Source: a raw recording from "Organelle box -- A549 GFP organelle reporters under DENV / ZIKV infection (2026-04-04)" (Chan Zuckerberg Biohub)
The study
Live human A549 lung adenocarcinoma cells, each well carrying one GFP-tagged organelle marker, were imaged in 3D every 6 h on a spinning-disk confocal, in uninfected, Dengue-virus-infected and Zika-virus-infected wells. The collection allows organelles to be compared across these conditions.

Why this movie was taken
It is one of nine uninfected control fields for the PEX3 marker, all from well D4; the infected wells are D5 (Dengue) and D6 (Zika). Left: GFP-tagged PEX3, marking peroxisomes, as a maximum projection that may not span the whole cell depth, shown at gamma 0.7; bright parts can saturate. Right: label-free phase reconstructed from brightfield, one plane. Five frames at 0, 6, 12, 18 and 24 h after the first; 0.352 µm per pixel. Filming began a few hours after virus was added to the infected wells. Contrast is fixed; bleaching, drift and focus are not corrected. Cells can move, divide or detach unseen between frames. Fields may overlap and are not independent replicates. Predicted nucleus and membrane channels are not shown.

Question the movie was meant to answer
Without virus, how do the PEX3 signal, its distribution in cells, and cell shape and number look over 24 h, as a baseline for the infected wells?

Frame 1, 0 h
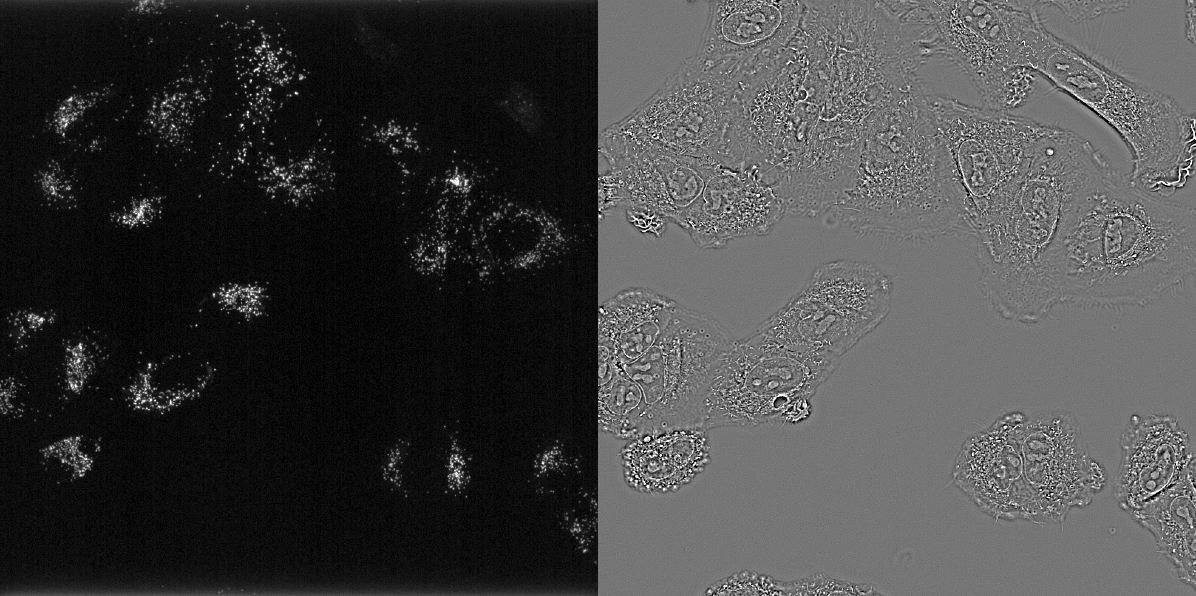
These A549 lung epithelial cells carry peroxisomes marked by GFP-PEX3, a peroxisomal membrane protein. From other work, PEX3 docks PEX19, the chaperone that delivers newly made membrane proteins, so it supports both the growth and the formation of peroxisomes. These organelles oxidise very-long-chain fatty acids, help make ether lipids, handle hydrogen peroxide and host the antiviral adaptor MAVS. Flavivirus capsids have been reported to bind PEX19 and lower peroxisome numbers, although the loss may not depend on that binding (PMC8874546), so this uninfected field shows how much the population varies without virus.

At the start, the cells are well spread and mostly grouped in subconfluent islands, with nucleoli visible in many nuclei, granular cytoplasm, thin lamellar edges and ample open substrate. Most contain many separate PEX3 puncta, as expected for individual peroxisomes. The puncta gather near the nucleus, forming one-sided caps in some cells and partial rings around a dark nucleus in others, while the thin margins hold few. This probably reflects the thicker perinuclear cytoplasm and microtubule-based positioning.

Cells already differ: compact ones hold dense clusters, flatter ones scattered puncta. Two cells at the upper right show mainly faint perinuclear haze. The elongated one also holds a few weak puncta, so it probably has peroxisomes but little tagged PEX3; peroxisomes outside the projected depth could also contribute.

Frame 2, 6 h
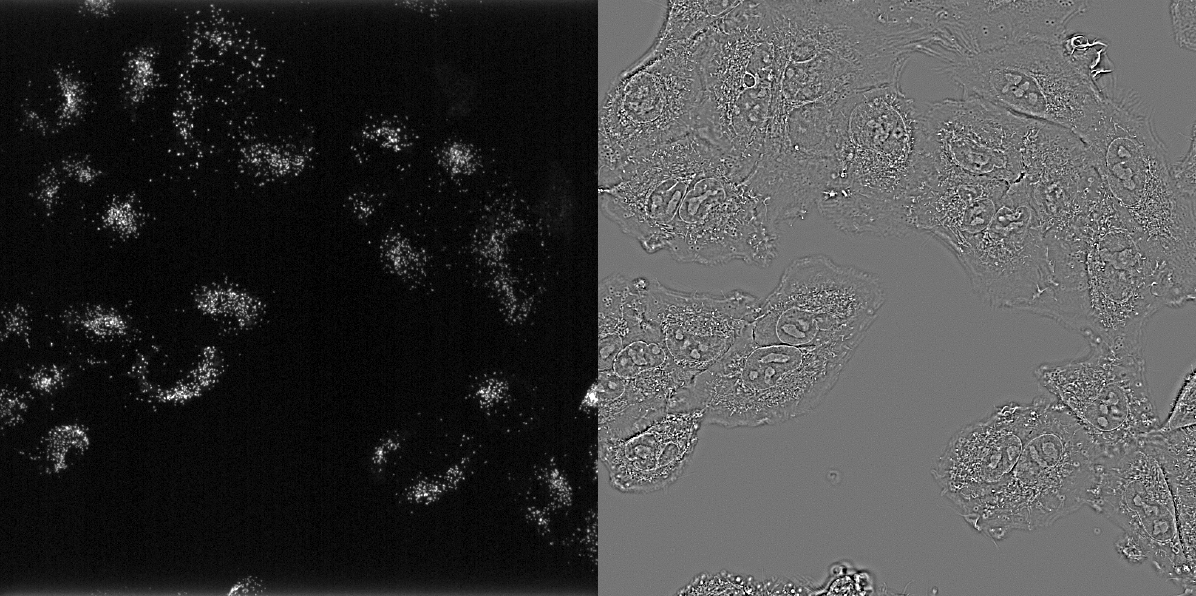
The cells spread and migrate while keeping their peroxisomes as separate puncta, with no overall loss of PEX3 signal. The compact cell at lower left has flattened against the island above. The upper-right group has advanced into open substrate, and a cell now bridges the gap toward the lower-right cells. This is probably ordinary lamellipodial crawling plus re-formed cell contacts. I see no clear mitotic figure, and six hours could hide a division.

Peroxisomes have rearranged within cells. In the lower cell of the central pair, puncta that lay mostly on one side of the nucleus now form a crescent along the side facing the open substrate, although the nucleus has barely moved. Transport on reorganised microtubules, or a change in where the cytoplasm is thickest, could explain this.

Two cells at upper right still show mainly haze, as two did at 0 h. If they are the same cells, persistently low tagged-PEX3 is likelier than a chance focus miss. Autofluorescence could account for part of so weak a signal.

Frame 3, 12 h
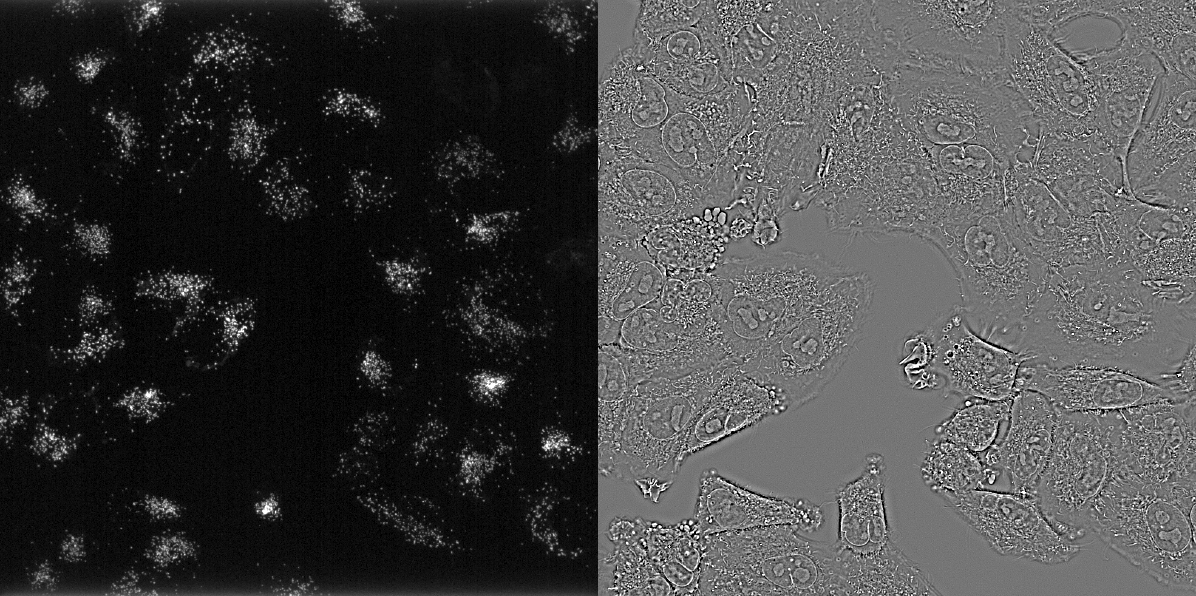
The population is becoming denser while its peroxisomes stay intact: more cells now carry separate PEX3 clusters, and the islands have spread into much of the open substrate. Migration into the field clearly contributes, because several cells now occupy the lower margin, where only cell edges showed at 6 h. Division may add to this, but no mitotic figure is visible. The small adjoining cells on the left edge of the lower-right island may be recent daughters.

Several cells along the gap have become narrow or compact. Two, one near the bottom and one in the lower-right island, hold the densest, brightest PEX3 clusters. Retraction probably stacks peroxisomes in thicker cytoplasm, so brightness need not mean more PEX3. Blebbed, granular cells appear in the left island and in the lower-left corner. Stress or partial detachment could cause this, but the close-set nuclei in the corner would also fit recent daughters. PEX3 puncta persist at both sites.

In the central pair, one cell has a dense cap facing open substrate and a thin arc around its nucleus, suggesting that peroxisomes keep repositioning, though the pair's rearrangement makes identities uncertain. At least two haze-only cells remain at upper right, and a third hazy cell with weak puncta lies near the right margin. This strengthens the low-expression explanation.

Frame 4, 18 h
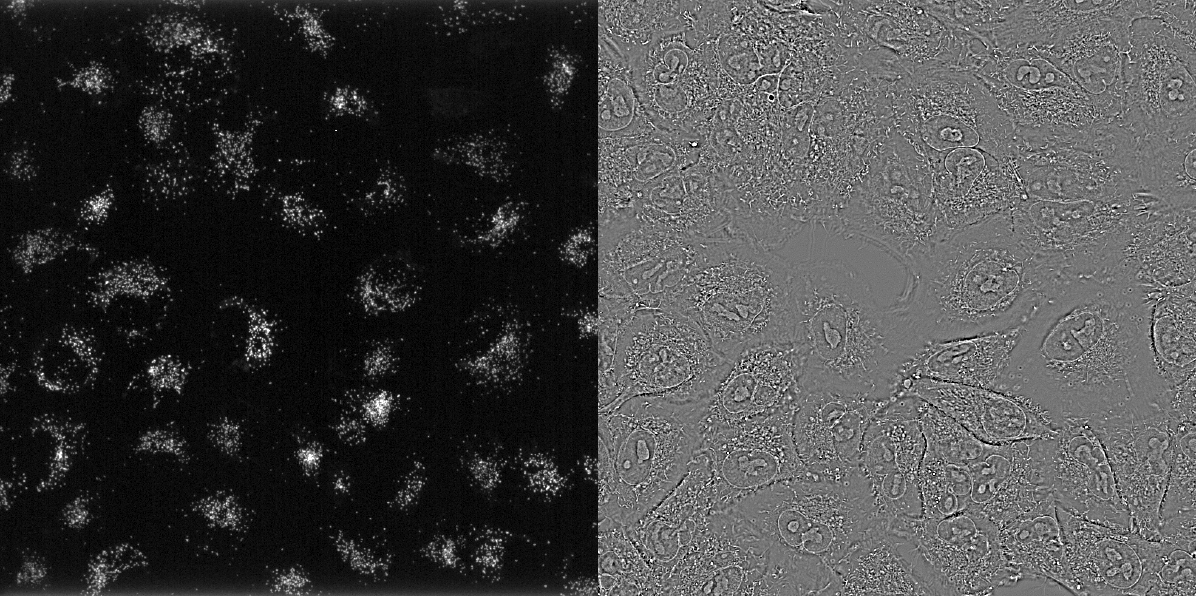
The cells have nearly closed the gap: the two islands now meet across the lower part of the field, leaving only a small open patch near the centre. Cells at its border extend smooth, thin sheets almost free of PEX3 puncta, so spreading and migration probably do much of the filling. More separate PEX3 clusters are visible, which fits division or immigration, but again no mitotic figure is evident.

Peroxisomes remain discrete and similarly bright. In the central pair, both dense caps persist beside the nuclei, with sparse arcs partly around them, so this asymmetry can last while cells move. The densest clusters now lie in narrow or compact cells where the islands meet, again consistent with stacking in thicker cytoplasm.

The blebbed shapes are no longer recognisable: flat cells with ordinary PEX3 clusters occupy both the left-island and lower-left sites. The blebbed cells may have re-spread, or they may have detached and been replaced, so their fate is unresolved. One haze-only cell remains clear at upper right, with a second, fainter one beside it, so low signal persists in this neighbourhood even though individual cells cannot be followed with certainty.

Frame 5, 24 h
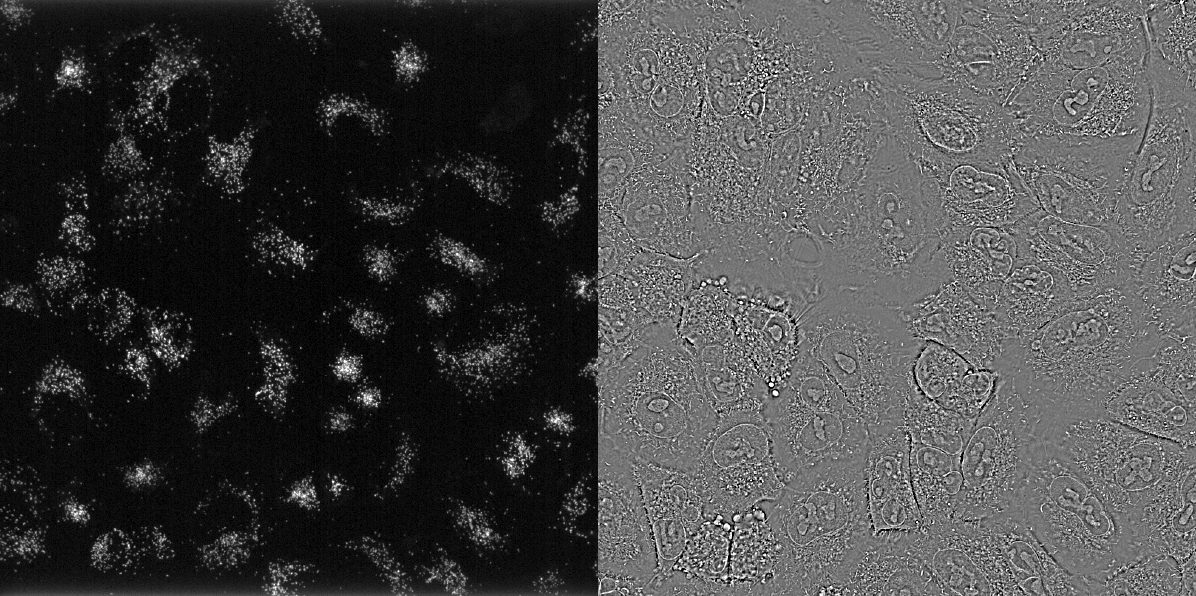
The cells have almost completed the sheet: the central opening is now mostly bridged by smooth, thin cytoplasm nearly free of PEX3 puncta. Spreading therefore probably closed the last space, while the tightly packed small cells to its right leave room for unseen division or immigration.

New blebbed, granular cells appear in the left-centre and as an adjoining pair near the bottom. Stress or early death could cause this, but the paired arrangement also fits daughters re-spreading after division. Their PEX3 puncta remain discrete, so blebbing has not brought visible peroxisome loss. Uninfected controls thus contain such shapes too, and blebbing alone cannot identify viral damage.

In the central pair, a dense cap persists beside one nucleus but has lengthened along it. The other member's broad cap is gone, and two adjoining blebbed cells with separate PEX3 clusters lie where it was at 18 h. That cell may have divided, or neighbours may have displaced it. Two bright clusters also occupy the compact, strongly outlined cell or cell pair nearby; division and rearrangement cannot be separated there either. Two haze-only cells persist at upper right, again favouring low tagged-PEX3. Across 24 h, peroxisomes stay punctate and perinuclear without general dimming, despite crowding and strong cell-to-cell variation.

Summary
These A549 cells keep their peroxisomes as many separate PEX3-marked organelles, gathered mainly around the nucleus, while they spread, migrate and crowd together. From other work, PEX3 supports peroxisomal membrane assembly, and microtubule transport helps set peroxisome position (PMC5888202). At 0 h, the cells form islands with open substrate between them, and their puncta form caps, partial rings or scattered fields. By 6 h, cells have advanced into the gap and one cell of the central pair has a crescent of puncta facing open substrate. By 12 h, there are more cells, several having entered along the lower margin, and some narrow or compact ones hold especially dense clusters. By 18 h, the islands meet, with thin, puncta-poor sheets bordering the last opening; by 24 h, the sheet is almost complete. Spreading closes much of the space, immigration adds cells, and division probably does too, although no clear mitotic figure is visible. Blebbed, granular cells at 12 and 24 h still hold discrete puncta.

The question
This field answers the question partly. All five frames show that, without virus, PEX3 stays punctate and mainly perinuclear, with typical punctum brightness within about 10% of its starting value. Caps, crescents, rings and scattered patterns coexist throughout. Cells become more crowded and often more compact. PEX3 clusters rise about 2.1-fold between 0 and 24 h (roughly 33 to 70), and resolved puncta rise by the same factor, so the field gains peroxisomes about in step with cell clusters. These are not exact cell or organelle counts. Clusters also rise 1.7- to 2.3-fold in three other uninfected fields of this well, and rounded cells resembling mitosis appear in two of them, which favours division as a general contributor. The movie cannot give peroxisome number or total PEX3 per cell, because puncta overlap, bright ones may saturate and the projection may miss depth. Division and death rates are unresolved at 6 h intervals. One field cannot set the normal range or show a viral effect; infected cells should be compared at matched density.

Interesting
1. Peroxisome caps may follow cell polarity. The crescent at 6 h and a cap at 12 h face open substrate in the central pair. The microtubule-organising centre or thicker cytoplasm might place them there. Confidence is low, given few cells and uncertain identities. Label centrosomes and microtubules, image every few minutes in full depth, then depolymerise microtubules.

2. Blebbed, granular shapes may sometimes be reversible. The compact granular cell or pair at lower left at 0 h is flatter at 6 h; both blebbed sites at 12 h hold flat cells at 18 h; and new blebbed cells appear at 24 h, two of them where one member of the central pair had been. In another uninfected field, an isolated granular, blebbed cell or pair at 0 h shows two closely apposed nuclei at 6 h and flatter cells at 12 h. Re-spreading after division would fit, but so would recovery from stress. Confidence is moderate for reversibility and low for division; test with frequent imaging, a DNA label and a caspase reporter.

3. Cells with mainly PEX3 haze recur at upper right, at least two in every frame. They may express little tagged PEX3 or lack normal peroxisomes, and autofluorescence may contribute. Weak puncta within the haze of one cell at 0 h favour low expression, with moderate confidence, although their identity is not tracked. Test by tracking them and staining PMP70 and catalase.

